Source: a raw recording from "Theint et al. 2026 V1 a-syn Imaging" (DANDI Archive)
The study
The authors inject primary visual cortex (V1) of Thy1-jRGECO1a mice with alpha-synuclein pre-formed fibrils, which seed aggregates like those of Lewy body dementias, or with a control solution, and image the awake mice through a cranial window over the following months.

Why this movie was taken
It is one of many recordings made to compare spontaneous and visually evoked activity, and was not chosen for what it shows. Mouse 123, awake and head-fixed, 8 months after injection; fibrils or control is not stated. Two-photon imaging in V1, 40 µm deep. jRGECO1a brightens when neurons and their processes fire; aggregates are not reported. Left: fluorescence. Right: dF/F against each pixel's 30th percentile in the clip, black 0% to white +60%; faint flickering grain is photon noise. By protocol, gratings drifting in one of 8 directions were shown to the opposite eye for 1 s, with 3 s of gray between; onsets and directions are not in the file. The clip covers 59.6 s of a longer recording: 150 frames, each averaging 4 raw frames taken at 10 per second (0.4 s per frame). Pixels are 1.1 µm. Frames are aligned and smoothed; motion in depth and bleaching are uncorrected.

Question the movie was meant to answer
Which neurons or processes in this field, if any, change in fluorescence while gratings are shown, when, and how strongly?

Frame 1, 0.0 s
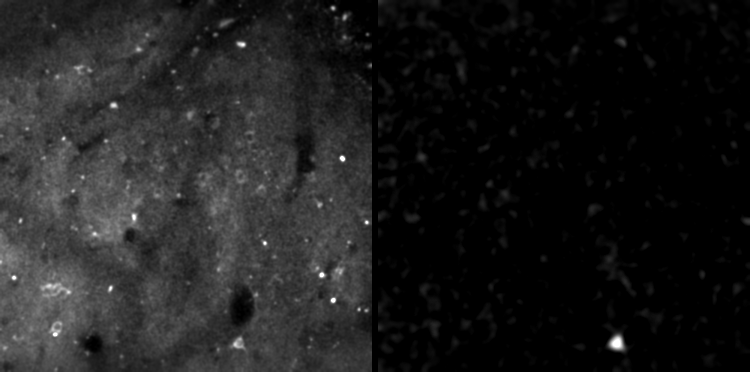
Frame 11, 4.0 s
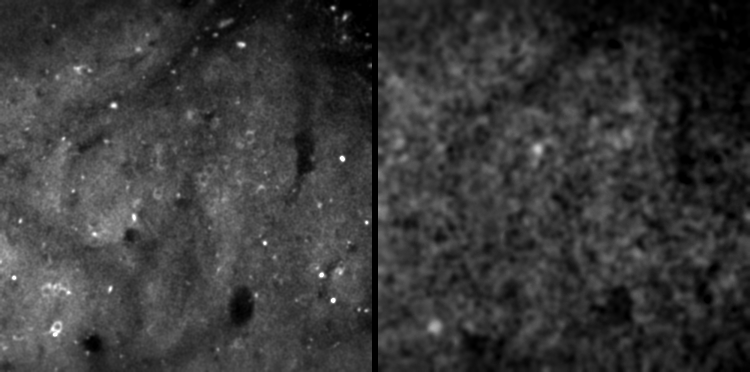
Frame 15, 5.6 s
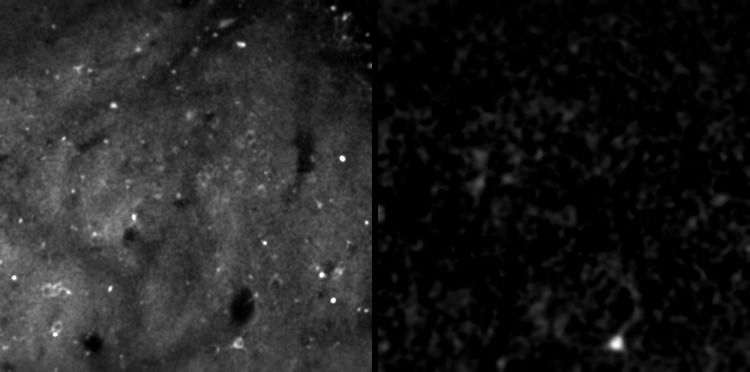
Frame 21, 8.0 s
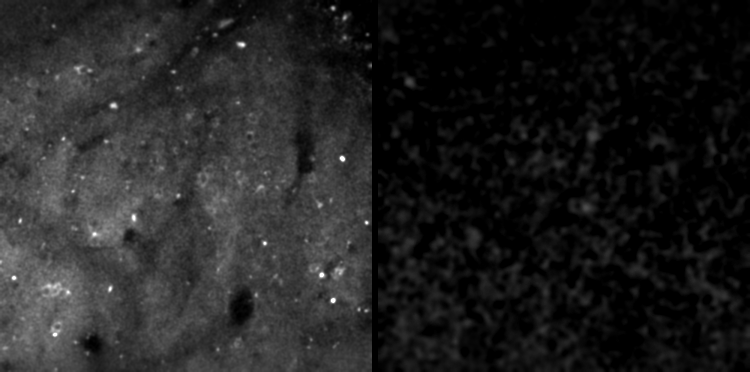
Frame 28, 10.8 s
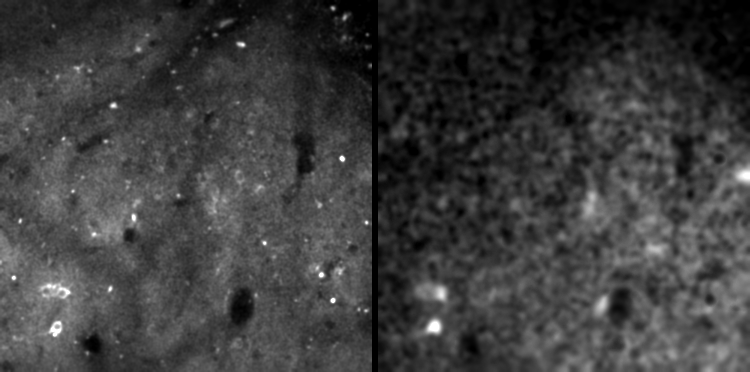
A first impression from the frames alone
One compact structure rises in step with the 4 s cycle and outlasts the neuropil wave. Seen: it brightens at 4.8, 16.8, 20.8, 29.2 to 29.6, 45.2 to 45.6 and 49.2 to 49.6 s, with a trace left at 37.6 s when nearly all other signal has vanished. At 29.6 and 45.6 s it is bright in nearly silent tissue. Earlier cycle averaging in the notes found a rise in 14 of 15 cycles. Known: jRGECO1a clears within a few tenths of a second in these mice, so persistence past the wave implies continuing calcium entry. Inference: it is a visually driven small cell, dendritic segment or bouton that responds to most directions, since it rarely skips a cycle.

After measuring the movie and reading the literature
A small V1 spot follows the grating timetable
One spot about 9 micrometres wide in a mouse's visual cortex brightened in most of 15 four-second cycles, as expected of an ordinary cell or process driven by gratings shown every four seconds, although no stimulus log was available to confirm it.

One bright structure, about 9 µm across, in the upper-middle of this V1 field brightens repeatedly. No stimulus log, behaviour record or z-stack exists here, and the site was not imaged under a black screen, so cause is inferred throughout.

What is seen is solid. At 20.8, 29.6 and 45.6 s it stands 22-36% above baseline while surrounding tissue is within 4% of its own, and the trace at 37.6 s is real; the 4.8 s event is not local. Some rise occurs in 14 of 15 cycles, but a clear one in nine, and 12 of 15 by another count. Nearly a third of its variation falls at one cycle per 4 s, the gratings' interval; the next best site reaches 0.22 and the best at any other frequency 0.21. Chosen blind from either half of the clip, the same structure comes first and recurs in the other half.

Grating-locked sites appear in four of four grating movies from three mice and in neither of two black-screen movies. A copy of this response inserted into the black-screen movies was detected at all 40 positions in each, though quarter-size copies usually were not. One grating movie is marginal: its maximum ties another frequency and its best site runs in antiphase. The timing relative to recording start agrees in the other three, but pooled phases are weak and bimodal. A 4.8 s period also gives a smaller rise, and the phase varies between cycles.

Bright immobile spots test for movement. Their subtracted traces correlated with the target in four of five cases, which needed explaining; raw, they correlate slightly negatively and carry almost no 4 s rhythm. Removing them, their surroundings and the target's ring lowers the rhythm to 20% but leaves it first-ranked. Averaging and excerpting blur timing but would affect the black-screen clips equally.

The first reader's stronger readings are not established. The spot does outlast the neuropil glow, but a one-second grating, 110-180 ms half-decay and 400 ms frames allow for that. Its decay is at the upper end of other cells here, on two events. Direction preference is untested. Its width argues against a single bouton; cell or dendrite is open.

The nearest paper opened reports that about half of superficial layer 2/3 V1 neurons respond to gratings. The source paper could not be opened, though its record names evoked activity as the subject. This is one ordinary responsive element, probably visually driven; nothing new about biology is shown.

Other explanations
1. Arousal or running rhythm near 4 s: about 5%. Against: the line is at 0.25 Hz in grating movies of three mice and in 0 of 2 black-screen movies; six other active structures in this field show no rise by the same count (5-10 of 15 positive, at most 3 clear). For: no behaviour record; one of the six somata has 0.25 Hz as its second-ranked frequency (0.073).
2. Stimulus-locked motion in depth or monitor light: about 3%. Against: raw 0.25 Hz fractions of five bright immobile spots are 0.001-0.046, none above 0.1 in any cycle; centroids of four steady. For: one spot ranks 4th at 0.25 Hz; a structure at a steeper depth gradient could behave differently.
3. Neuropil leak: about 1%. The ring has 5% at 0.25 Hz; regression leaves the line.
4. Chance pick: under 1%. Split-half test.
5. Persistence by prolonged firing, offset response or slow local decay: not separable at 0.4 s without onsets.
6. Broad direction response versus uneven direction order: unresolved; lag-8 correlation -0.39 on 7 pairs.

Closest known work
Nearest opened: PMC7092962 (passages read). About 50% of superficial layer 2/3 neurons in mouse V1 respond to drifting gratings, preferred response about 15.5% dF/F, mean OSI 0.36. Same: sparse superficial grating responses. Differs: other stimulus timing, and shallowest plane 150 µm rather than a nominal 40 µm. Left as new: nothing established beyond one more responsive element.

PMC6181368 (passages read): Thy1-jRGECO1a V1 neurons respond to 8-direction gratings; half-decay 110-180 ms by line, at 100-250 µm depth with logged stimuli. It supports the reader's 'few tenths of a second'.

PMC8643497 (passages read): hyperreactivity to whisking in somatosensory cortex after striatal fibrils; different area and question.

PMC6448874 (passages read): two-photon V1 orientation tuning with 8 directions; only some responders are classed as tuned, by different criteria.

Search abstracts only: PMC4460767 (broadly tuned VIP neurons), PMC6974354 (layer 5 tuft and soma calcium).

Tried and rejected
- Motion, light and neuropil leak: bright spots, rings and regression.
- Chance selection: split halves.
- Blind black-screen test: injected positive control detected.
- Same structure in rec_16235766: same tissue displaced -214, -61 px (correlation 0.95 vs median 0.22), site off-frame.
- Direction tuning from a 32 s order: no usable signal.
- Unusually slow decay: two peaks only, not established.
- Pooled clock phases: weak and bimodal, not relied on.
- 'Only this site is entrained': withdrawn. At a looser threshold (>0.13) 20 sites pass at 0.25 Hz here, against 1-4 at neighbouring frequencies.
- Processing artefact: 4-frame averaging to 0.4 s blurs onset and decay, and the excerpt is 15 whole cycles, which keeps 0.25 Hz in one bin. Neither creates a local line: black-screen clips processed alike show none, and it is in the raw-scaled left panel. Single-plane data, no projection.

